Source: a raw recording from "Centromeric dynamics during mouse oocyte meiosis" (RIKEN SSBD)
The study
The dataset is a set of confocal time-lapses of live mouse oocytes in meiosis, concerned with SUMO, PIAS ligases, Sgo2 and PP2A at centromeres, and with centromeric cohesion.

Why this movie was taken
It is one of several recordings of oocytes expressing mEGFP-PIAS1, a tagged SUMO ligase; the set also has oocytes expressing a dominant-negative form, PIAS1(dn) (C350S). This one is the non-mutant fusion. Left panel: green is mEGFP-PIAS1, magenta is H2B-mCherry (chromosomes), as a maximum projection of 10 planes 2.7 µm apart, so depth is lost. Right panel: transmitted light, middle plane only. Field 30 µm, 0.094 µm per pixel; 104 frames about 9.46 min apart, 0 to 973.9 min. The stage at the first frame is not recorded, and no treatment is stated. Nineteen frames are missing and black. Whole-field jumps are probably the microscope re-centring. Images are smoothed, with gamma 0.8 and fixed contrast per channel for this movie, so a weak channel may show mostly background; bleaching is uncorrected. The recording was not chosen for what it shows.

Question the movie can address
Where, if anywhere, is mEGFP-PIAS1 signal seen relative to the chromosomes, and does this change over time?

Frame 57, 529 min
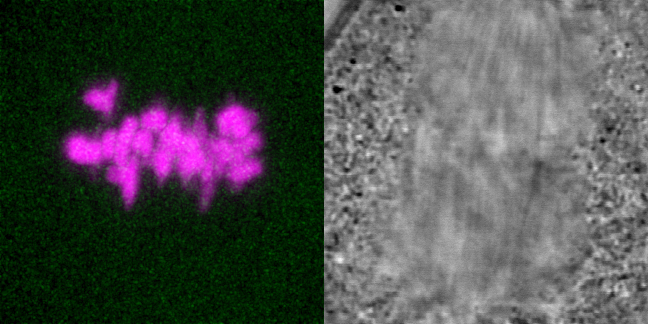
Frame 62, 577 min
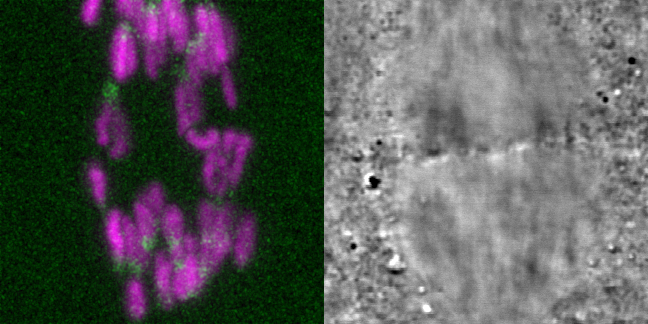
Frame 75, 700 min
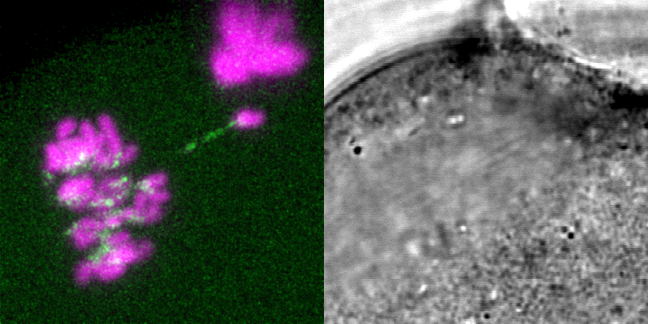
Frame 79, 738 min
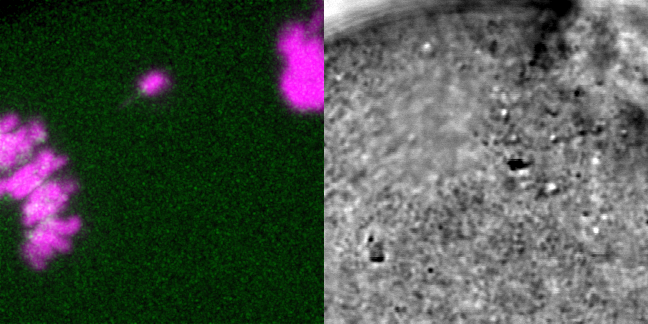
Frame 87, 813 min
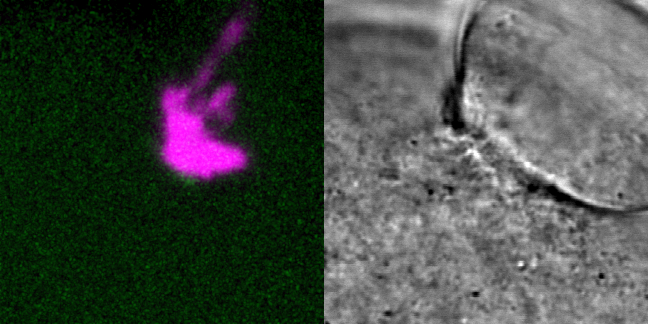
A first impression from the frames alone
Beaded mEGFP-PIAS1 thread without visible H2B ties a stray chromosome to the others, then ends free and fades. The frames show a narrow beaded mEGFP-PIAS1 thread spanning the roughly 7 µm gap at 690 min. At 700 min it is about 5 µm long with a free end, and it fades by 719-728 min without a clear snap-back. No H2B is visible along it. The background does not describe PIAS1 on threads. It is known that stretched centromeric DNA can form histone-poor ultrafine bridges in other cells, and that SUMO ligases and topoisomerase II act at centromeres. I infer that it is either an ultrafine-bridge-like pericentromeric fibre between entangled chromosomes, or stretched pericentromere or kinetochore material pulled out from one chromosome. Fading before recoil would fit PIAS1 unloading from a persisting fibre as well as relaxation.

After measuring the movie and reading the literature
PIAS1-coated thread trails a stray egg chromosome
In one mouse egg after the first meiotic division, a small stray chromosome body trails a thin thread coated with tagged PIAS1; the thread also carries faint histone that stays visible after PIAS1 fades, so this thread looks like drawn-out chromatin and not a histone-free DNA bridge, though its exact origin is untested.

What could not be tested comes first: there is no centromere, DNA, ultrafine-bridge or tubulin label, no z-stack, no oocyte with GFP alone, and the call limit ended before H2B on the sister movie's threads could be measured. All numbers are from one thread in one oocyte.

After polar-body extrusion the retained chromosomes spread and one small H2B body strays. A beaded PIAS1 thread trails from it in 3 of 3 available frames of 74-77: z 13-16 at frame 75, 7 at frame 77, none from 78. Green across the whole gap at frame 74 was not confirmed.

The thread is not histone-free. H2B is on it beyond 2 µm from the stray in 7 of 7 frames, including 4 of 4 after PIAS1 is undetectable, at about 15-35 grey levels against over 100 on chromosomes. At frame 77 its outer part has red without green, so leakage does not explain it; a green body in L13 gave at most about 4% red. Some side-window comparisons showed no red excess (listed under details).

H2B reach goes from 7.2 µm (75) to 8.5 (77), 6.8 (78), 4.3 (79) and about 4 (80-82). This looks like slow retraction after PIAS1 loss. But the raw data are a maximum projection of planes 2.7 µm apart: tilt would shorten the image, coarse sampling could make beads and gaps, a free end could be thread leaving the stack, and two objects could appear joined. Projection could not by itself create the H2B on the thread or its movement with the stray.

The likeliest origin is drawn-out centromere-side chromatin (about 65%), since PIAS1 caps lengthen into strands on other chromosomes too, also in L3 and L13. Pericentromeric identity, spindle pulling and the stray's former partner are inferred. Against it, L3 threads at frames 67 and 80 showed no clear H2B by eye, though one at frame 70 did, so an ultrafine-bridge-like fibre stays at 15%.

Long threads recur by eye in 1 of 2 dividing wild-type sister movies, short strands in the other. The dominant-negative fusion does not gather on chromosomes and so tests nothing here. Overexpression is a live concern.

The source paper was not reachable. From memory it reports PIAS near centromeres after anaphase I, making threads a by-product. The nearest paper opened shows SGO2 pericentromeric bridges in human oocytes. I rate this a new case of a known kind, of moderate interest.

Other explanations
1. Ultrafine-bridge-like fibre between entangled chromosomes: about 15%. For: thin, beaded, and L3 threads at frames 67 and 80 lack clear H2B by eye. Against: H2B in 7 of 7 frames on this thread. Untested: PICH, BLM, topoisomerase II.
2. Chromatin pulled from the stray alone, never joined to the others: about 12%, compatible with much of the best explanation. For: ends short of the group at frame 75 (green 6.5, H2B 7.2 µm) and green not measured across the gap at 74. Against: fainter continuation by eye at 74.
3. PIAS1 on a microtubule bundle: about 4%. Against: H2B. Tubulin untested.
4. Bleed-through or compression giving false H2B: about 2%. Against: red without green at frames 77-82.
5. Chance alignment in projection: about 2% for the thread's link to the stray, since it follows the stray over frames 74-82; its link to the main group is much less secure.
6. Overexpressed PIAS1 altering the chromatin: untested, and can hold together with the best explanation.

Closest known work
Nearest opened: PMC7617652 (passages): in human oocytes SGO2 cups joined by a pericentromeric bridge across the sister junction. Same: a cohesion-pathway protein along chromatin linking sisters. Differs: human, SGO2, fixed super-resolution, no long trailing threads or PIAS1. Left as new: a PIAS1-coated thread on a stray body in a live mouse oocyte, with H2B outlasting PIAS1, in one oocyte.
PMC9194678 (opened, passages): SUMO at pericentromeric heterochromatin of maturing mouse oocytes and around meiotic chromosomes. Differs: fixed, PML focus; no match for thread in what was returned.
PMC8629431 (opened): peri-centromeric cohesin protection lost after meiosis I in mouse; no match for SUMO, PIAS or stretch.
Abstract openings only: PMC4207608, heterochromatic threads between homologues in fly oocytes; PMC3338505, PMC8565832, PMC4686863, PICH/BLM ultrafine bridges in mitosis; PMC2938479, stretch and recoil in yeast anaphase.
Recalled, not tested: condensin loss in mouse oocytes lets centromeric chromatin stretch; that search could not be run.

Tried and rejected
First script failed on a missing module. A max-in-window profile biases values upward, so it was used only for same-frame comparison with side windows; several of those comparisons showed no red excess and are listed. An automated ridge search ran into the main group at long radii; its reach values are not used. A contiguous-reach rule stopped H2B at 1.5-1.6 µm in frames 77-78, attributed to the filter's dark rim around the bright stray and to the break between thread and stray; replaced by segment lists cut off before the main group. The replacement was chosen after seeing that failure; the H2B in those frames is also visible in the images. PIAS1(dn) movies rejected as an absence control; no red thread seen at high gain in L24, not measured, and L23 not checked in red at high gain.

